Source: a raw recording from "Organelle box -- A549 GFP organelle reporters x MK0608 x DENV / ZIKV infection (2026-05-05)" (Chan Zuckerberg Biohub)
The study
Live A549 human lung adenocarcinoma cells, each well carrying one GFP organelle marker and one mCherry virus reporter, are imaged in 3D with or without dengue or Zika virus, and with the viral replication inhibitor MK-0608 or its solvent DMSO.

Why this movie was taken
It is one of 16 fields of well F2, the uninfected DMSO control for comparison with uninfected MK-0608 (F3) and Zika plus DMSO (F4) wells. Top left: GFP-TOMM20 (mitochondrial outer membrane), maximum projection that may not span the cells' depth. Top right: label-free phase, one plane. Bottom left: mCherry pAL17, a Zika translocation sensor; from general knowledge, such sensors are anchored in the endoplasmic reticulum and enter the nucleus once cut by viral protease. Its projection is not stated. Bottom right: merge, GFP green, mCherry magenta. Spinning-disk confocal, 0.353 µm per pixel; 4 frames at 0, 6, 12 and 18 h after the first. Contrast is fixed, gamma 0.7; bright parts can saturate. Bleaching, drift and focus are uncorrected. Cells can move, divide or detach unseen between frames; fields may overlap. Not chosen for its content, it may be uneventful.

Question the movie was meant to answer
Without virus or drug, what do the mitochondria, the sensor's distribution and the cells' shape and number do over 18 h, if anything changes?

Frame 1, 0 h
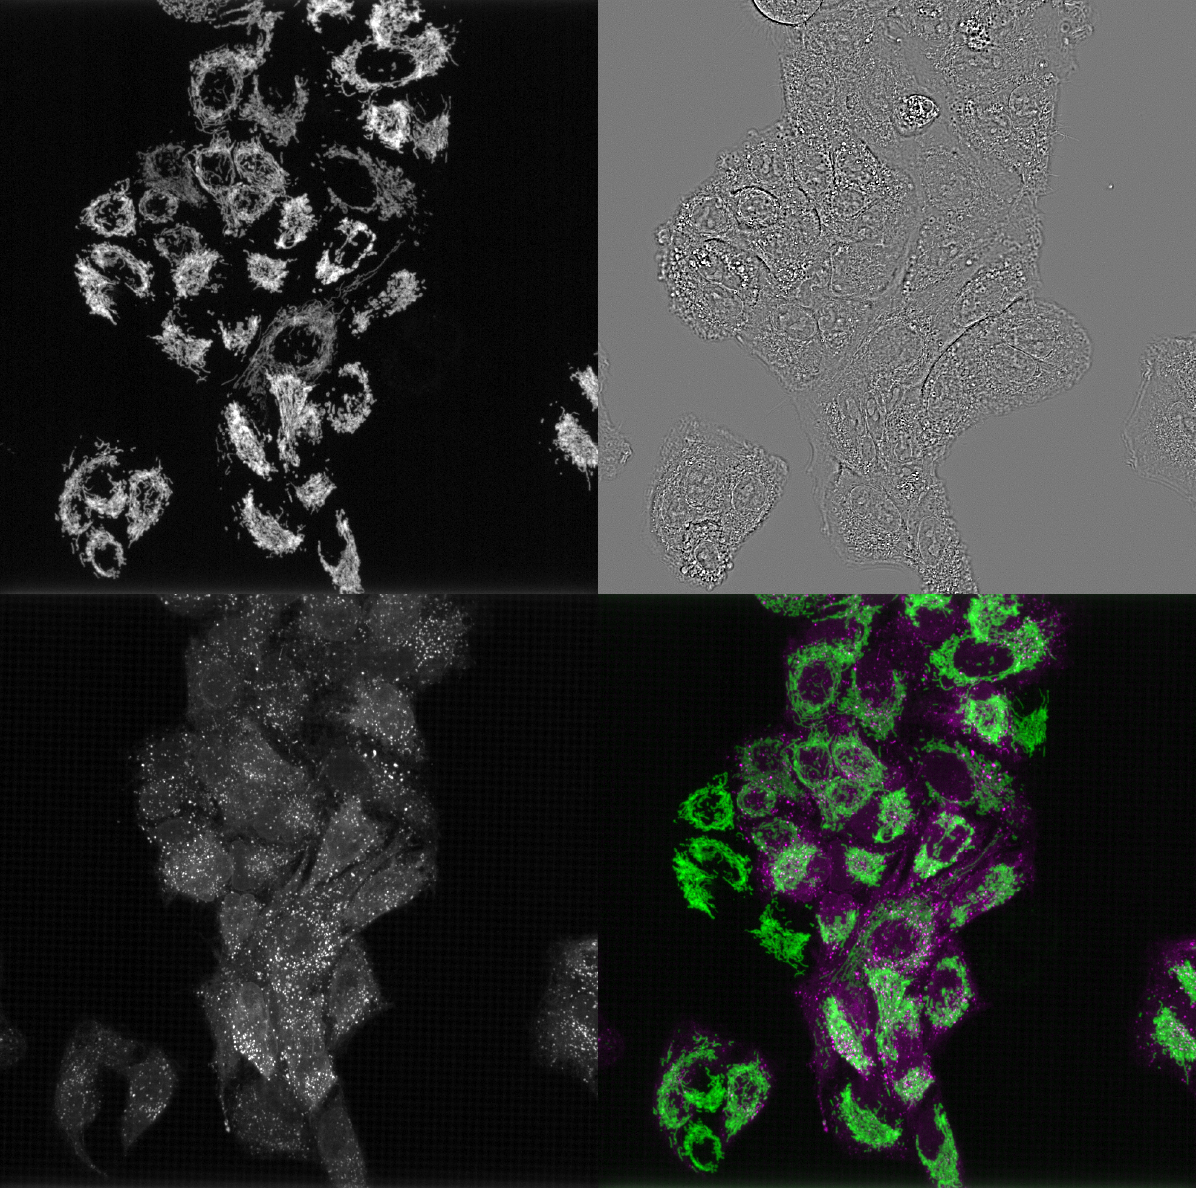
These A549 lung carcinoma cells grow as an epithelial island with free edges, so they have room to spread, migrate and divide; cells cover a little under 60% of the field. GFP-TOMM20, part of the import machinery on the mitochondrial outer membrane, outlines an organelle network that is continually remodelled by fusion, fission and transport along microtubules. The pAL17 sensor should stay out of the nucleus unless viral protease cuts it; a similar GFP sensor stays cytoplasmic in uninfected A549 cells (PMC5850402). With neither virus nor drug, this well shows how much all of this varies over 18 h on its own.

The mitochondria now mostly surround the nuclei as tubular networks, but cells differ. One spread cell in the island's centre sends long, thin mitochondria into its processes, while several neighbours pack theirs into dense clusters, and one has thick, clumped ones. The sensor gives a diffuse cell-body signal plus many bright puncta, and many nuclei are dimmer than the cytoplasm around them, as expected without protease. The puncta are probably sensor aggregates or mCherry persisting in lysosomes, where its fluorescence survives acid (PMC3931630). Expression is mosaic: some cells carry TOMM20 with little sensor, and phase shows a broad lobe of cells almost lacking both, so cell counts need phase. In the separate lower-left cluster, one cell is already ringed by refractile vesicles. One compact, granular, refractile body near the top carries little TOMM20; it is probably dying or dead, though a marker-poor mitotic cell cannot be excluded from one frame.

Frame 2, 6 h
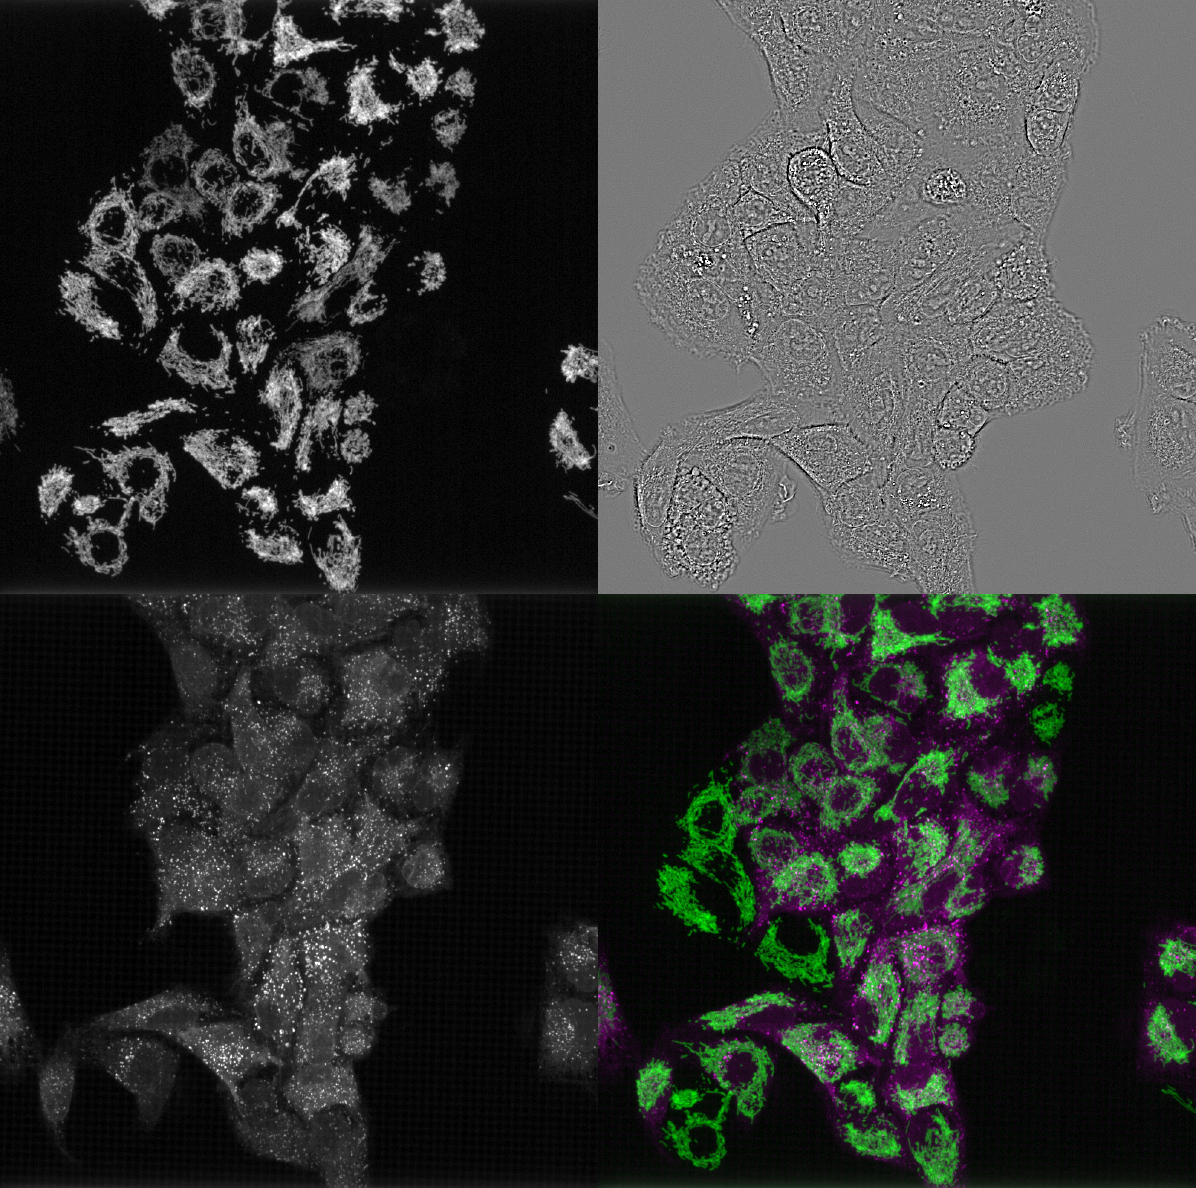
The island is closing on its neighbours by migration and probably growing by division, and cells now cover about 65% of the field. Spread cells bridge the gap to the lower-left cluster, one with its mitochondria drawn out along its long axis, as expected when they follow microtubules in an elongated cell. At the upper right edge, two small TOMM20-positive, sensor-poor cells sit where one such cell was, so they are probably its daughters; a second compact pair on the lower right flank, carrying both markers, looks similar. Neither mitosis was caught.

The spread central cell cannot be followed with certainty. Two neighbouring cells now have its fine, dim network: one gathered around a visibly smaller nucleus near the old position, the other elongated with long parallel mitochondria where its process ran. They could be daughters, or one could be the same cell reshaped, so a loss of its extensions is not established. Elsewhere the networks stay tubular, with no general fragmentation. In the lower-left cluster, refractile vesicles now fill much of a cell area that was only rimmed before, suggesting growing storage or vacuolation. The sensor remains punctate without clear nuclear enrichment, and the lobe nearly lacking both markers persists. A compact granular body still lies among the upper cells; if it is the same one, six hours favours dying over mitosis.

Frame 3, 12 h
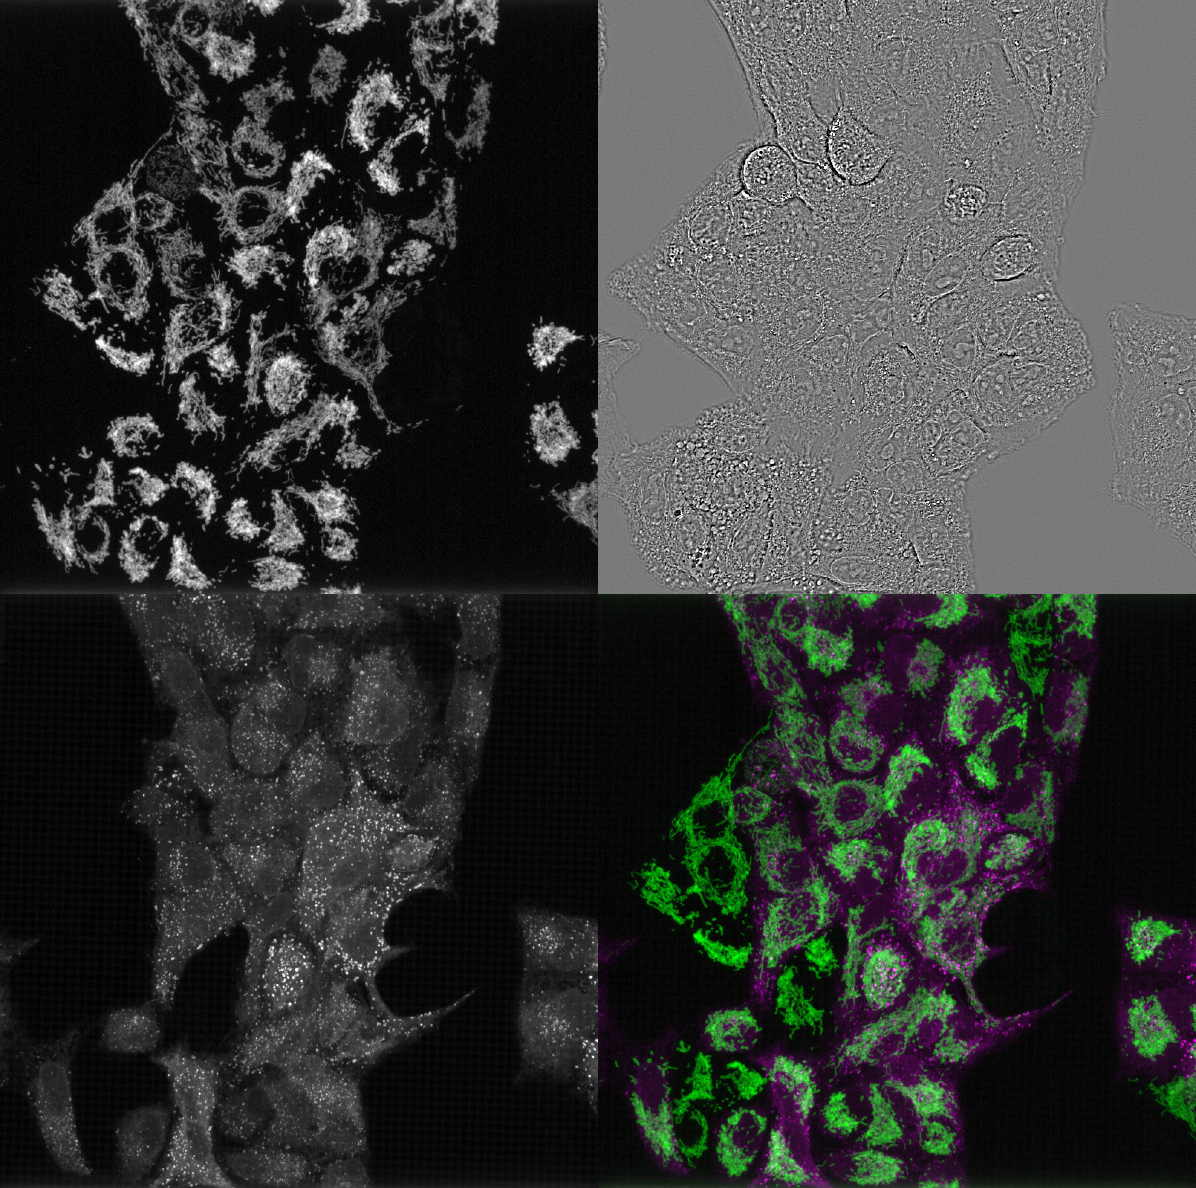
The island is fusing with the lower-left cluster into one sheet: phase shows cells filling most of the gap that was only bridged at 6 h, probably by spreading and migration plus some division, and covering about 73% of the field. The suspected daughters at the upper right edge are no longer a compact pair. Flat, sensor-poor cells with drawn-out mitochondria now lie just inside the margin, as expected if the daughters respread after mitosis, but sensor-labelled cells occupy the edge itself, so the match is uncertain.

A cell on the upper left flank has rounded up, its TOMM20 now in short pieces spread through the body without a nuclear void. It is probably the unusually dim cell that lay flat there at 0 and 6 h. That fits mitosis, when CDK1 acting on Drp1 drives mitochondrial fragmentation in other cells (PMC8595210), though no chromosomes are visible. A second, sensor-labelled cell in the upper centre has also rounded, but its mitochondria still ring a clear nuclear space, so it is probably not at the same stage. On the right flank, a compact, rounded cell carries short, globular mitochondria, while a labelled neighbour sends mitochondria down a long process; phase shows the apparent voids beside that process are occupied by marker-poor cells.

Most networks stay tubular, and the sensor stays punctate without clear nuclear enrichment. Refractile vesicles now occupy a wider lower-left region spanning several cells. The granular body persists and remains TOMM20-poor, strengthening the case for a dead cell.

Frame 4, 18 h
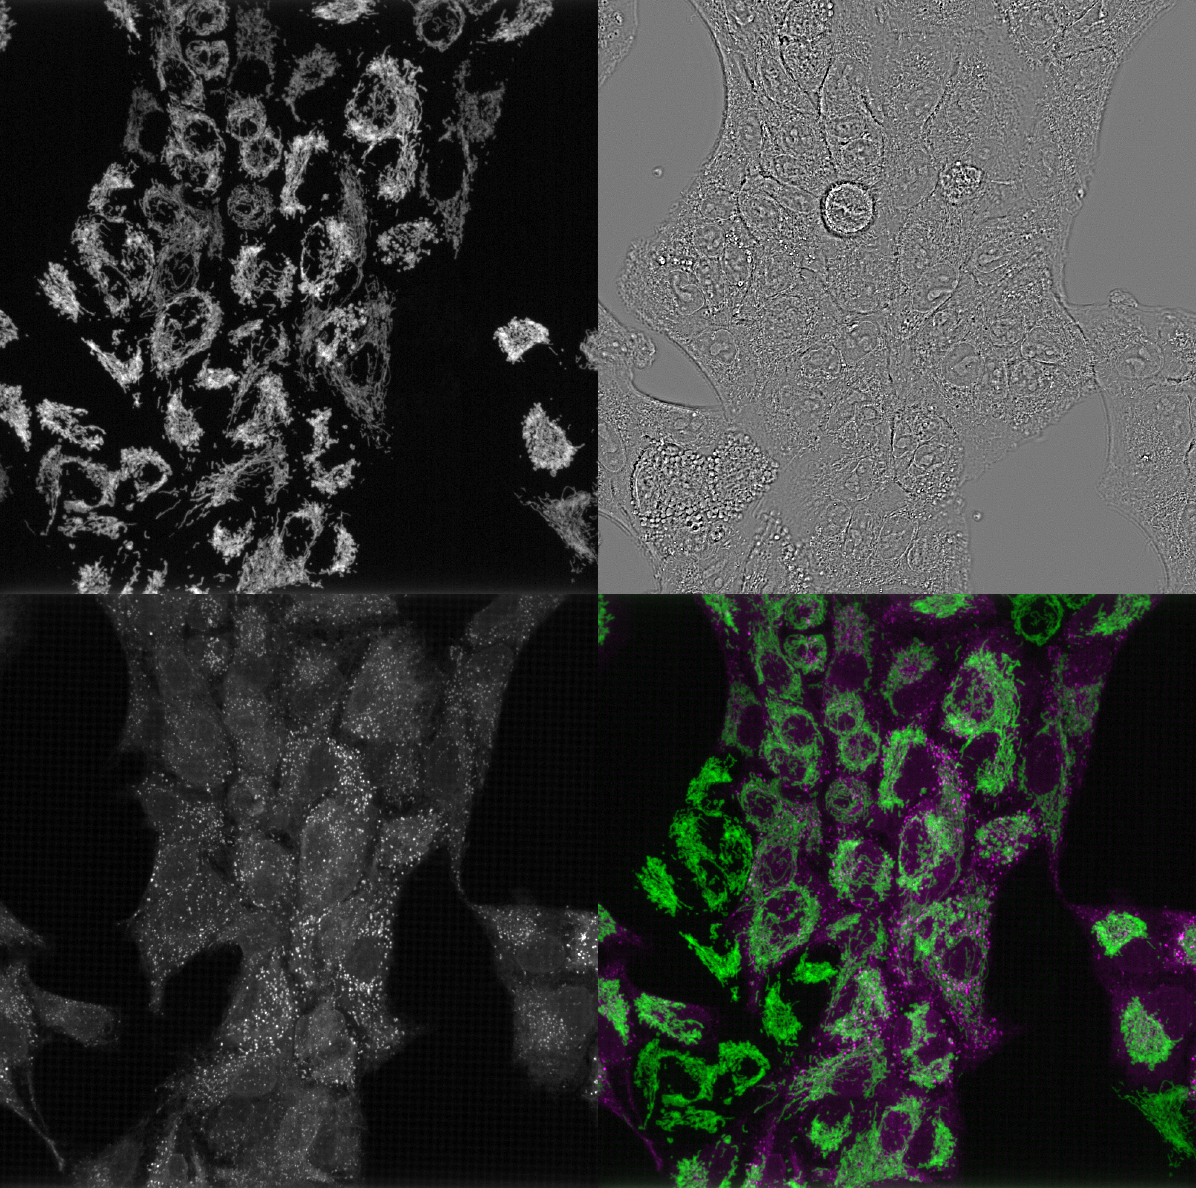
The island has now also met its right-hand neighbours: phase shows continuous cells, with a sensor-labelled strand spanning the contact, while clefts remain below and at lower left. Cells cover about 80% of the field. Spreading and migration probably drive this, with division adding cells. In the upper centre, two small cells with ring-like mitochondrial networks sit where a rounded cell lay at 12 h, probably its daughters. Just below them another cell has rounded up, its mitochondria around a central clearing; phase shows a bright, irregular bar there, which fits condensed chromosomes and mitosis. The dim cell that had rounded on the upper left flank is gone as a sphere. Two flat patches of similarly dim TOMM20 now lie near its site, possibly its daughters, though they are too far apart to be sure.

The right-flank cell has withdrawn its long process, and fine mitochondria fan through its body. Two nearby cells still carry the globular mitochondria seen there at 12 h; one has flattened since, arguing against imminent death. Swelling, fragmentation or clustering from TOMM20 overexpression could explain them, but not infection or drug. The lower-left vesicles persist, most densely packed in a cluster of cells that retain TOMM20-labelled networks; droplets or vacuoles, perhaps from stress, are possible.

The sensor remains punctate without clear nuclear enrichment, and the TOMM20-poor granular body persists, consistent with an attached dead cell.

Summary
These uninfected A549 cells form a motile epithelial sheet, in which spreading, migration and probable division close gaps while mitochondria reshape with each cell. At 0 h an island with free edges stood apart from its neighbours. By 6 h elongated cells bridged the gap to the lower-left cluster, and two compact pairs looked like new daughters. By 12 h phase showed that gap mostly filled, with two rounded cells in the upper left and upper centre. By 18 h the island also touched its right-hand neighbours, two small cells lay near the former site of one 12 h rounded cell, and another cell had rounded around a probable chromosome bar. Cells covered about 58, 65, 73 and 80% of the field at the four times.

TOMM20-labelled networks stayed mainly perinuclear and tubular. They extended along processes in spread cells and became compact or shortened in some rounded ones, plausibly as microtubules and fission-fusion balance changed. The sensor remained diffuse plus punctate throughout. Refractile vesicles ringed one lower-left cell at 0 h, filled more of that cluster by 6 h and persisted to 18 h.

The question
Partly answered. Without virus or drug, mitochondria vary widely between cells, but the population shows no general fragmentation or collapse in any of the four frames. The sensor shows no clear nuclear enrichment from 0 to 18 h, as expected without viral protease. In one Zika field of the same series many nuclei become plainly sensor-bright, so the sensor can report a large change; signal above or below nuclei could still hide weak ones. Cells spread and join into a more continuous sheet, and another field of this well and an uninfected MK-0608 field also fill in. Cell number probably rises, supported by the 6 h pairs and the 12 to 18 h rounded-cell sequence. However, six-hour gaps, cells crossing the borders and marker-poor cells prevent a count. Single fields cannot establish the drug or Zika comparison.

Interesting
1. Cells rich in TOMM20 but poor in sensor remain grouped on the left flank, and a lobe lacking most of both markers persists on the right. These may be clones with silenced or missing reporters. The patches are clear; clonality is a guess. Lineage tracking, reporter genotyping and sorting with regrowth would test it, and matter because sensor-poor cells could hide infection.

2. Lower-left cells become packed with refractile vesicles over the first 6 to 12 h, although labelled mitochondria persist there. The buildup looks real, but its content is uncertain: lipid droplets, swollen endosomes or lamellar bodies. Long-cultured A549 cells can make lipid droplets and multilamellar bodies (PMC5085087), but whether these cells do so is unknown. BODIPY, LAMP1 and dextran labelling would help separate them.

3. A right-flank cell, rounded with globular mitochondria at 12 h, appears flatter at 18 h and keeps the globules. This could be reversible stress, a TOMM20 overexpression effect or incomplete recovery after mitosis; I am only moderately confident it is the same cell. Imaging every few minutes with TMRM and a chromatin marker, plus endogenous TOMM20 staining in unlabelled cells, would distinguish these.

